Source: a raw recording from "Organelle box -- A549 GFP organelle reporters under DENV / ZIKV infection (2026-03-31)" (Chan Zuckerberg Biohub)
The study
Live A549 human lung adenocarcinoma cells, each well carrying one GFP-tagged organelle marker, were imaged in 3D every 6 h on a spinning-disk confocal under four conditions: two uninfected wells, one with Dengue virus and one with Zika virus. Filming began a few hours after virus was added to the infected wells; no dose is given.

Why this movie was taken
It is one of 17 uninfected control fields for this marker (wells A6 and B6; this one is A6), for comparison with 9 Dengue and 9 Zika fields. It was not chosen for what it shows. Left: GFP-RAB11A, marking recycling endosomes, as a maximum projection that may not span the cells' whole depth, reduced in size, gamma 0.7, with the brightest parts possibly saturated. Right: label-free phase of the same field, one plane, reconstructed from brightfield. There are only 4 frames, at 0, 6, 12 and 18 h after the first; 0.352 µm per pixel. Cells can move, divide or detach unseen between frames. Contrast is fixed; bleaching, drift and focus are not corrected. Machine-predicted nucleus and membrane channels are not shown.

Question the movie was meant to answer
Without virus, how do the RAB11A signal and the cells look over 18 h, and what, if anything, changes?

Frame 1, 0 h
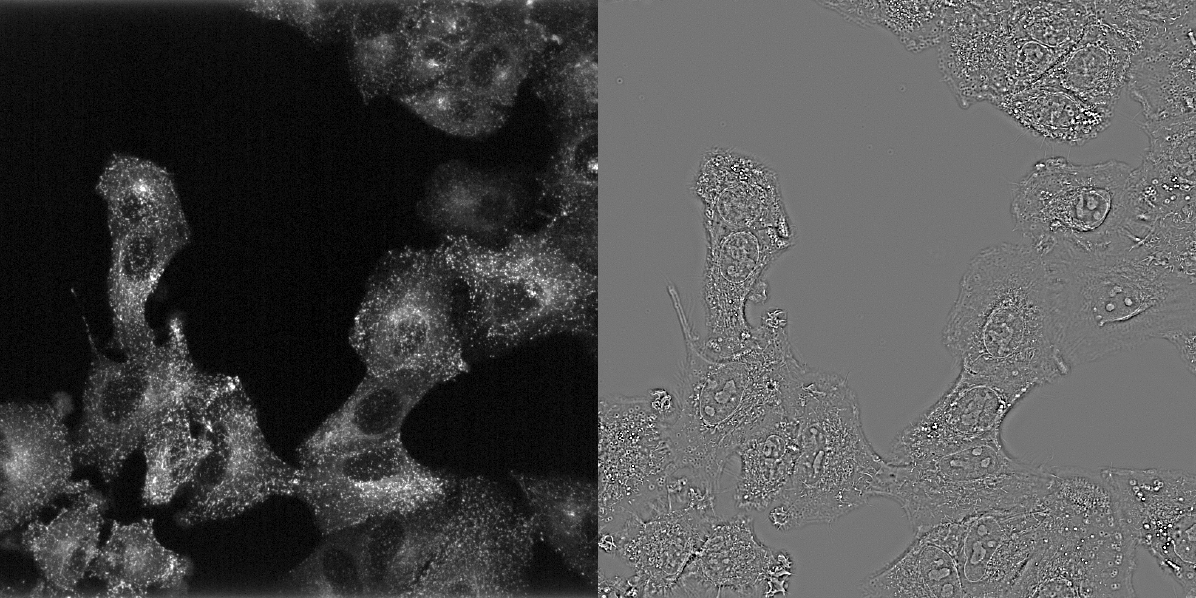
These A549 lung epithelial cells constantly internalise plasma membrane and send much of it back. RAB11A, a small GTPase, directs the slower return route: in its GTP-bound, membrane-attached form it recruits effectors such as the FIP proteins and, through them, myosin V and microtubule motors, which carry receptors, integrins and junction proteins outward. In many cell types these endosomes gather around the centrosome and also scatter toward the periphery. This uninfected field sets the baseline for growth, movement and marker drift against which Dengue or Zika effects would be judged.

At the start the recycling system looks intact but differs from cell to cell. GFP-RAB11A marks many separate puncta reaching the cell margins, over a haze that probably includes cytosolic RAB11A held by GDI. Some cells concentrate the marker beside or around the nucleus, one as a dense band along one side, while nuclei stay mostly dark. One spread cell near the upper island is dim and blurred, from low expression or because it lies partly outside the projected depth.

The cells are subconfluent, in flat, joined islands with open substrate to move into. Phase shows well-spread cells with clear nuclei and nucleoli, and no obvious mitotic rounding; the few small, granular bodies at their edges could be blebs or remnants of dead cells.

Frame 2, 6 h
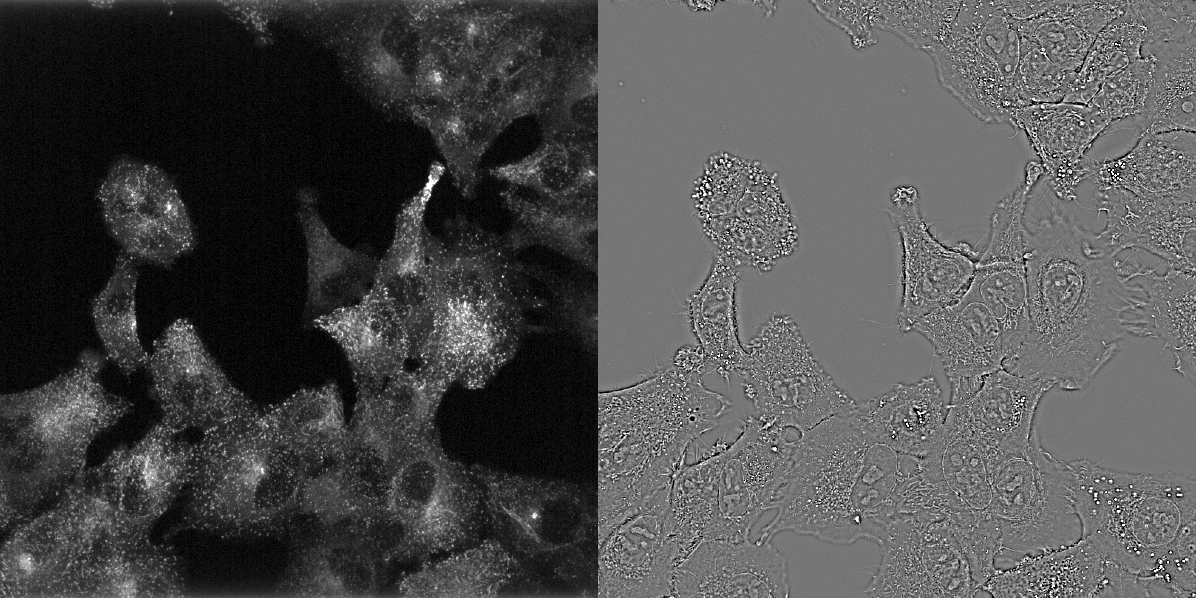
The A549 cells are multiplying and moving into open substrate, while RAB11A recycling endosomes remain punctate. Cover rises from about 60 to 69% of the field as visible nuclei rise from about 24 to 32, so added cells, from division or entry, matter more than enlargement of each cell. In the upper island a pair of small nuclei lies where one sat before, which fits a division between frames.

The lower islands now form a more continuous sheet. One cell extends a tapered process toward the upper island, packed with RAB11A puncta to its tip. This fits delivery of membrane and integrins during protrusion, but a thick, narrow process also concentrates signal, and it could be a retracting tail. Fine strands between separated neighbours look like retraction fibres, suggesting adhesions are being released as well as made.

The column that rose from the lower island, with two nuclei at 0 h, is replaced by a compact, granular body joined to a narrow cell. The body shows three nuclear outlines and several RAB11A foci, and the narrow cell has its own nucleus. A tight cell group, with a division or an arrival since 0 h, is likelier than one contracted or mitotic cell. No field-wide loss of marker is evident.

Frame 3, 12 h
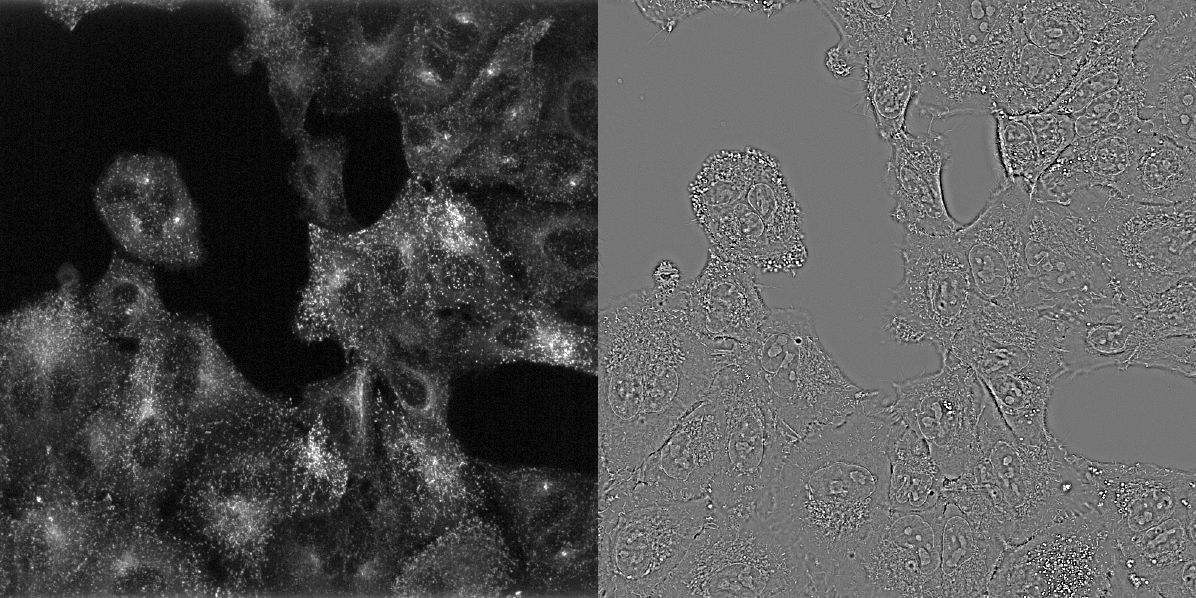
The A549 cells are closing their open substrate by joining into one sheet: the central and upper groups now meet along a broad front, leaving a small pocket between them and a larger gap to one side. Cover reaches about 80% and visible nuclei about 43, so the sheet is gaining cells faster than area. In the upper island a second single nucleus has given way to two within one compact outline. A cell near the lower edge that had one nucleus and one tight RAB11A focus is replaced by two nuclei, each with its own focus. Both fit division with the recycling compartment re-forming in each daughter, although mitosis fell between frames and a neighbour could have moved in.

The tapered process seen at 6 h is gone, and spread cells occupy that region, though the gap in time hides whether it advanced or retracted. A lobe at the free margin is full of RAB11A puncta, which fits membrane and integrin recycling at a motile edge, but local thickness could add to the signal. A dim cell bridging the groups has crisp phase detail, so low expression probably explains its weak marker.

The compact group keeps three nuclei and three now-distinct RAB11A foci, as expected if each is a cell with its own centrosome, though a multinucleate cell remains possible. It has widened from about 1,150 to 1,360 µm². The narrow cell below has broadened into the sheet. RAB11A remains punctate, with no field-wide dimming.

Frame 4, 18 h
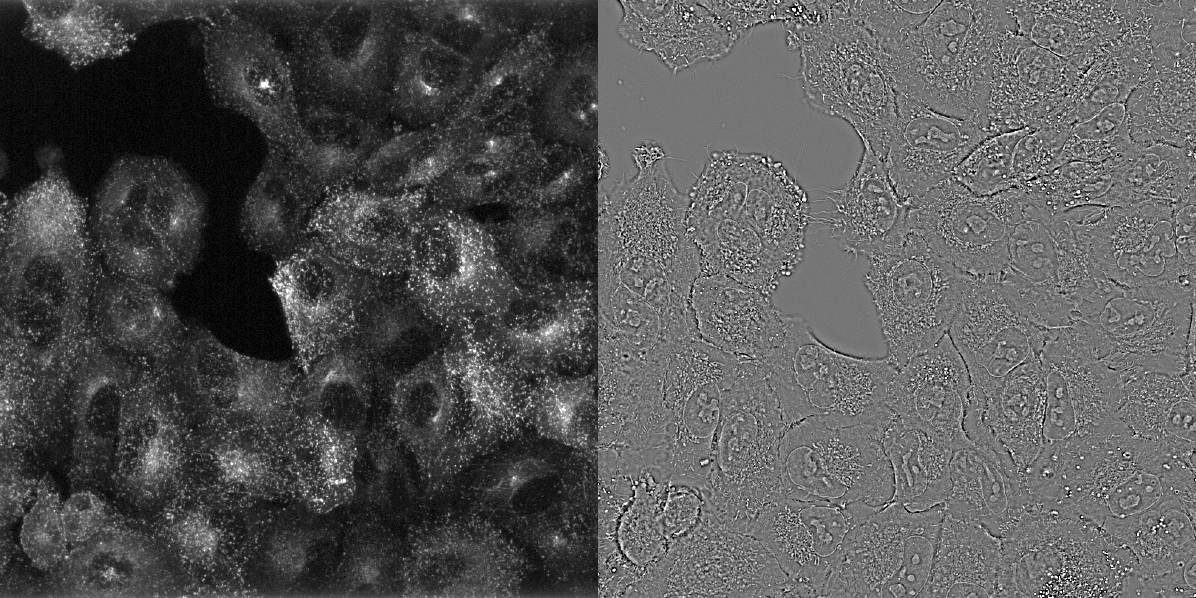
The A549 cells have nearly completed their sheet: the pocket and the side gap left at 12 h have filled with flat cells, and open substrate remains only on one side. Cover is about 93% and visible nuclei about 49, twice the number at 0 h, while covered area per nucleus has fallen from about 1,100 to 840 µm². The sheet has therefore closed mainly by gaining cells, through division and entry, rather than by each cell spreading wider. At the remaining gap, one cell concentrates RAB11A puncta along its free margin, consistent with recycling toward that edge, though local thickness could add signal. Its neighbour's smooth, concave border suggests tension, perhaps from an actin cable. Fine strands link the three-nucleus group to a cell across the gap and could be filopodia or retraction fibres.

That group has widened again, to about 1,600 µm². Its three RAB11A foci persist but are roughly a quarter weaker, with more diffuse signal and fine strands around them, as if it were flattening. Near one corner, two compact, thick-edged bodies lie side by side; they could be recent daughters or poorly attached cells, since no division was seen.

RAB11A remains punctate, with tight juxtanuclear foci still in the upper-island cells and thread-like signal in a few dim cells. Without virus, density and contacts change far more than the marker, whose differences lie mainly between cells.

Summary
A549 cells keep internalising plasma membrane, and RAB11A endosomes return part of it, with receptors, integrins and junction proteins, to the surface. In other cells, motors recruited by RAB11A effectors move these carriers between the centrosome region and the periphery. Here GFP-RAB11A marked scattered puncta over a haze, with clusters beside some nuclei, at every time point.

At 0 h the cells formed joined islands with wide open substrate. By 6 h the lower islands were more continuous, and one cell had a tapered, puncta-rich process. By 12 h that process was gone and the central and upper groups met along a broad front. By 18 h the remaining gaps had filled except on one side. Cover rose from about 60 to 93% of the field while visible nuclei roughly doubled (about 24, 32, 43, 49), so added cells, from division and entry, built the sheet more than spreading did. Paired nuclei where one had been fit divisions between frames. A tight group with three nuclei from 6 h widened through 18 h. RAB11A-rich free edges fit recycling toward moving margins, but neither vesicle transport nor cargo was observed.

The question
Without virus, the RAB11A pattern stays broadly the same: puncta, haze and perinuclear clusters appear in all four frames. Mean signal over cell-covered area stays within about 6% of its 0 h value, and punctum density stays near 80 to 95 per 1,000 µm², so there is no field-wide dimming or collapse into one compartment. The cells change far more, from open islands to a nearly continuous, more crowded sheet. Most remain flat with clear nuclei, and there is no widespread rounding or loss. Three other uninfected fields, from both wells, also close without dimming. Signal was not measured cell by cell, and crowding, thickness and uncorrected bleaching could offset one another and hide modest changes. Nuclei were counted by eye and some may be missed. Six-hour gaps cannot give division rates, and uninfected fields alone cannot show a virus effect.

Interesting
1. RAB11A is a tight juxtanuclear spot in some cells and scattered in others. Upper-island cells have tight spots at all four times, and probable daughters there and near the lower edge have their own. This persistence makes cell-cycle stage alone an unlikely cause; expression level, centrosome anchoring or another inherited cell state fits better. The difference is clear, its cause unknown. Test by tracking lineages with a centrosome marker, a cell-cycle reporter and endogenous RAB11A staining.

2. The three-nucleus group keeps three RAB11A foci, but they weaken by roughly a quarter between 12 and 18 h, with more diffuse signal and fine strands, as its area grows from about 1,360 to 1,600 µm². Spreading may disperse endosomes along microtubules, or focus and thickness may have changed. I am fairly sure of the change and unsure of the mechanism, or whether the group is three cells or one. Test with membrane and microtubule labels, full-depth imaging every few minutes, and nocodazole.

3. A few cells carry refractile granules in phase: one near the lower edge has them from 0 h, and a neighbour has a dense perinuclear patch at 6, 12 and 18 h. RAB11A is no brighter at the granules than beside them. They could be lipid droplets, lysosomes or lamellar-body-like organelles; A549 cells form multilamellar bodies in long-term culture (PMC5085087). I am fairly sure of the granules, not their identity. Test with BODIPY, LysoTracker and ABCA3 staining.

